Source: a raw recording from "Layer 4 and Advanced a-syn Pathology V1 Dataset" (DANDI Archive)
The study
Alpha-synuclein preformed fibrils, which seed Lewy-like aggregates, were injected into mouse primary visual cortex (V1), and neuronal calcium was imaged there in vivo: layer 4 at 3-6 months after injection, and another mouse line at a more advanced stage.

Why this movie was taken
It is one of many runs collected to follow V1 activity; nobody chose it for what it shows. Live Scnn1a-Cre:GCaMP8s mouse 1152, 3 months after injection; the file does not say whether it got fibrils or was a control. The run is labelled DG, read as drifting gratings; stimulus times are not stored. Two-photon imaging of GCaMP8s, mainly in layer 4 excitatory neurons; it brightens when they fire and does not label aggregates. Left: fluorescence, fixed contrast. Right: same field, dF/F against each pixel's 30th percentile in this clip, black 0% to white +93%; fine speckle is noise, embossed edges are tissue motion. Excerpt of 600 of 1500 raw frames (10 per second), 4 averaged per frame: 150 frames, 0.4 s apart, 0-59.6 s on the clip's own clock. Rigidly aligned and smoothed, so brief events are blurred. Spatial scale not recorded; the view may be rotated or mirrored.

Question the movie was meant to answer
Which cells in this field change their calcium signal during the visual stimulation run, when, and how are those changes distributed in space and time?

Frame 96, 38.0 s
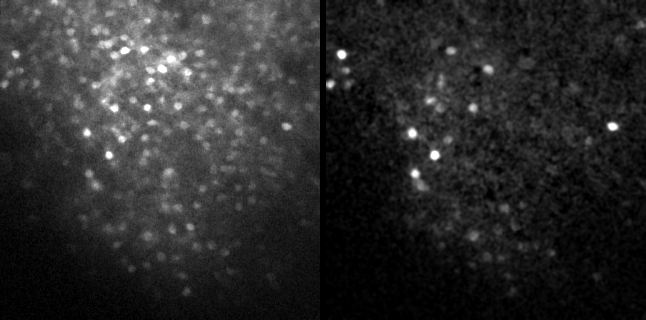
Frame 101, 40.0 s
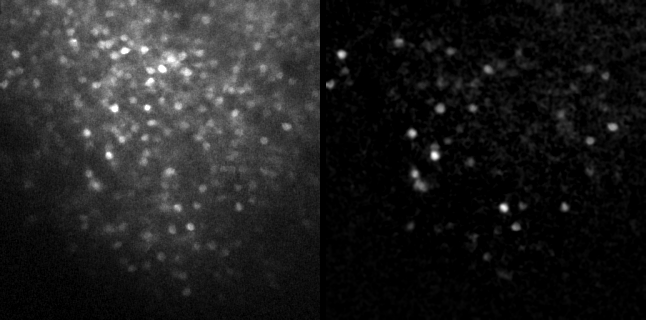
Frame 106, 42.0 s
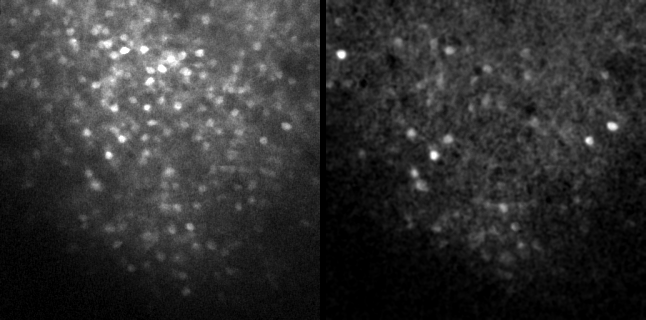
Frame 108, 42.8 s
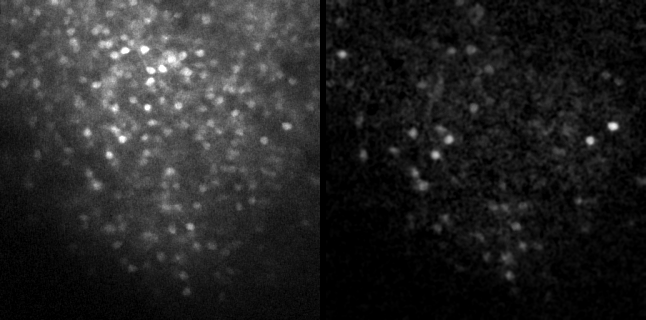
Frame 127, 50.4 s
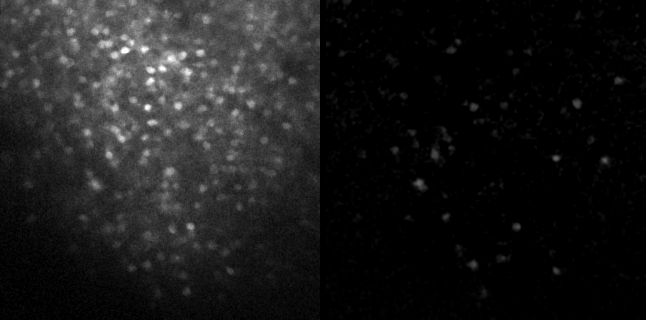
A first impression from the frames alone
A fuzzy flank soma stays raised for about 19 s, across several lulls. This spot becomes active at 38.0 s, is very strong at 38.8 s, and is still raised in nearly every sampled frame to 57.6 s, including the deep lulls at 40.8, 50.4 and 56.4 s; it is weakest at 56.0 s. The notes stress the upper-group cell's 6 s bridge, but this is about three times longer. GCaMP8s should clear within a second or so after spiking stops, so repeated firing in every cycle, slow calcium clearance, or a step in depth that brings a brighter soma into focus are the options. Altered calcium handling would be relevant to alpha-synuclein work, but this mouse's treatment is unknown and nothing here shows that cause.

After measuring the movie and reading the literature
A cell re-fires each cycle, not stuck on
One nerve cell in mouse visual cortex stays brighter than before for about 26 seconds, but it brightens again on all six of the waves of activity that cross the whole field in that time, so repeated firing is more likely than a cell stuck on, although mildly slow calcium clearing cannot be ruled out.

What cannot be tested comes first: whether the cell spikes during the lulls (frames are 0.4 s averages), what drives it (no stimulus times or behaviour), and any disease effect (treatment unknown).

The first reader saw a blurred soma on the left flank that seemed to switch on at 38 s and stay raised for 19 s. The raised signal is real. After local background is removed, the soma is quiet from 24 to 33 s, and none of its five four-second minima from 40 s to the end returns to that level. The timing is wrong: it begins at 33.6 s, drops almost to baseline at 36.4 s, and is still raised in the last frame. The duration is at least 26 s; 19 s reflects sampled stills.

The signal is a train of pulses. Six field-wide activity peaks occur after 33.6 s, and the cell peaks within 0.8 s of all six; no time shift of 60 matches that locking. Seventeen of 170 other regions correlate with it above their own shifted maximum. The raised floor is rarer: only three other regions share it by a strict rule, so it should not be called a property of the group. Nor is 33.6 s a special onset: 19 regions stepped up then, against 16 earlier.

Clearance is not clearly abnormal, but leans slow. After seven peaks the cell retained 51-89% of peak at 1.2 s, at the 44th to 91st percentile of 245 peaks in 70 other regions. Four of seven fell faster than a simulated six-second clearance, yet deconvolution excludes no decay constant up to four seconds. Sensor decay in V1 has a published median of 0.14 s and maximum of 0.67 s, so sensor decay alone fails.

Could processing make this? Averaging and smoothing blur pulses and could fill short gaps, which makes lulls look shallower, but cannot make a 26 s floor. Percentile scaling affects the right panel only; my traces use the left, with 8-bit rounding. The excerpt hides the end of the event. No focus or alignment step occurs at onset. Spill from the upper soma fails because that soma fades earlier. Two overlapping cells may share the outline; controls vary comparably.

Long raised runs appear in all five other movies, most in a spontaneous run of the same mouse and in one region each in two grating runs. The same field could not be found in them. The nearest opened study, of seeded mice, reports unchanged transient decay. Nothing beyond one further example is new here. The best reading, at about 75%, is repeated firing on each field-wide wave.

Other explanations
1) Slow calcium clearance in this cell (about 12%). For: raised floor; falls lean slow; deconvolution allows 0.6-4 s. Against: 6 of 6 re-rises, falls inside the field's range, 4 of 7 faster than a simulated 6 s clearance. Published jGCaMP8s half-decay after a visual stimulus in V1 is median 0.14 s, maximum 0.67 s, so sensor decay alone cannot hold a 26 s floor.
2) Depth or lateral step (about 4%). For: many ROIs step up near 33.6 s, 1 down. Against: flat sharpness, epochs and shifts; pulses within the raised period. No structural channel, so a small z shift is not fully excluded.
3) Two overlapping somata taking turns (about 25% as a contributor, compatible with the main explanation). For: patch ratio 0.88-1.06 before 44.8 s, 0.51-0.57 after; NMF separates an upper-left part active after about 46 s. Against: centroid wander at the 51st-77th percentile and second-mode strength at the 32nd-41st percentile of other active ROIs; control cells' ratios also move. Not established.
4) Bleed-through from U or neuropil (about 5% as the main cause): U fades earlier, and the floor survives local subtraction. Correction is imperfect, and shared neuropil may inflate the locking.
5) Alpha-synuclein effect: untestable; treatment unknown, aggregates unlabelled.

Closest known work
Nearest: PMC8643497 (opened, passages): cortical in vivo calcium imaging 9 months after intrastriatal PFF seeding; isolated transient decay and half-decay unaltered; cites earlier work in Thy1 human a-syn mice with slower decay. Same: PFF model and the clearance question. Differs: area, injection site, age, indicator, known treatment; no single long-raised cell under gratings. What is left as new: only this one example in a mouse of unknown treatment, no new principle.
PMC10060165 (opened): jGCaMP8s kinetics in mouse V1. Same: sensor and V1. Differs: not an a-syn study; half-decay measured after a visual stimulus.
PMC8376248 (opened, passages): co-active groups in layer 2/3 visual cortex, spontaneous and grating-evoked, some neurons tied to locomotion. Same: co-active groups. Differs: layer, sensor, not an a-syn study.
PMC11452489 (not opened; abstract opening only): plateau depolarisations behind calcium transients in cultured neurons; a lead only.

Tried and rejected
Two-source split of the fuzzy soma: suggestive patch ratio, no more position wander than other cells. Depth-step test: no support. Matching the field in the two other mouse-1152 movies: failed. Deconvolution: cannot separate trough firing from decay constants up to 4 s. Synchronous onset at 33.6 s as a special event: weakened, 19 ROIs against 16 earlier. Shared floor across a large group: rejected, only 3 other ROIs by the strict rule. First script failed on a missing library. Full 1500-frame data not available.

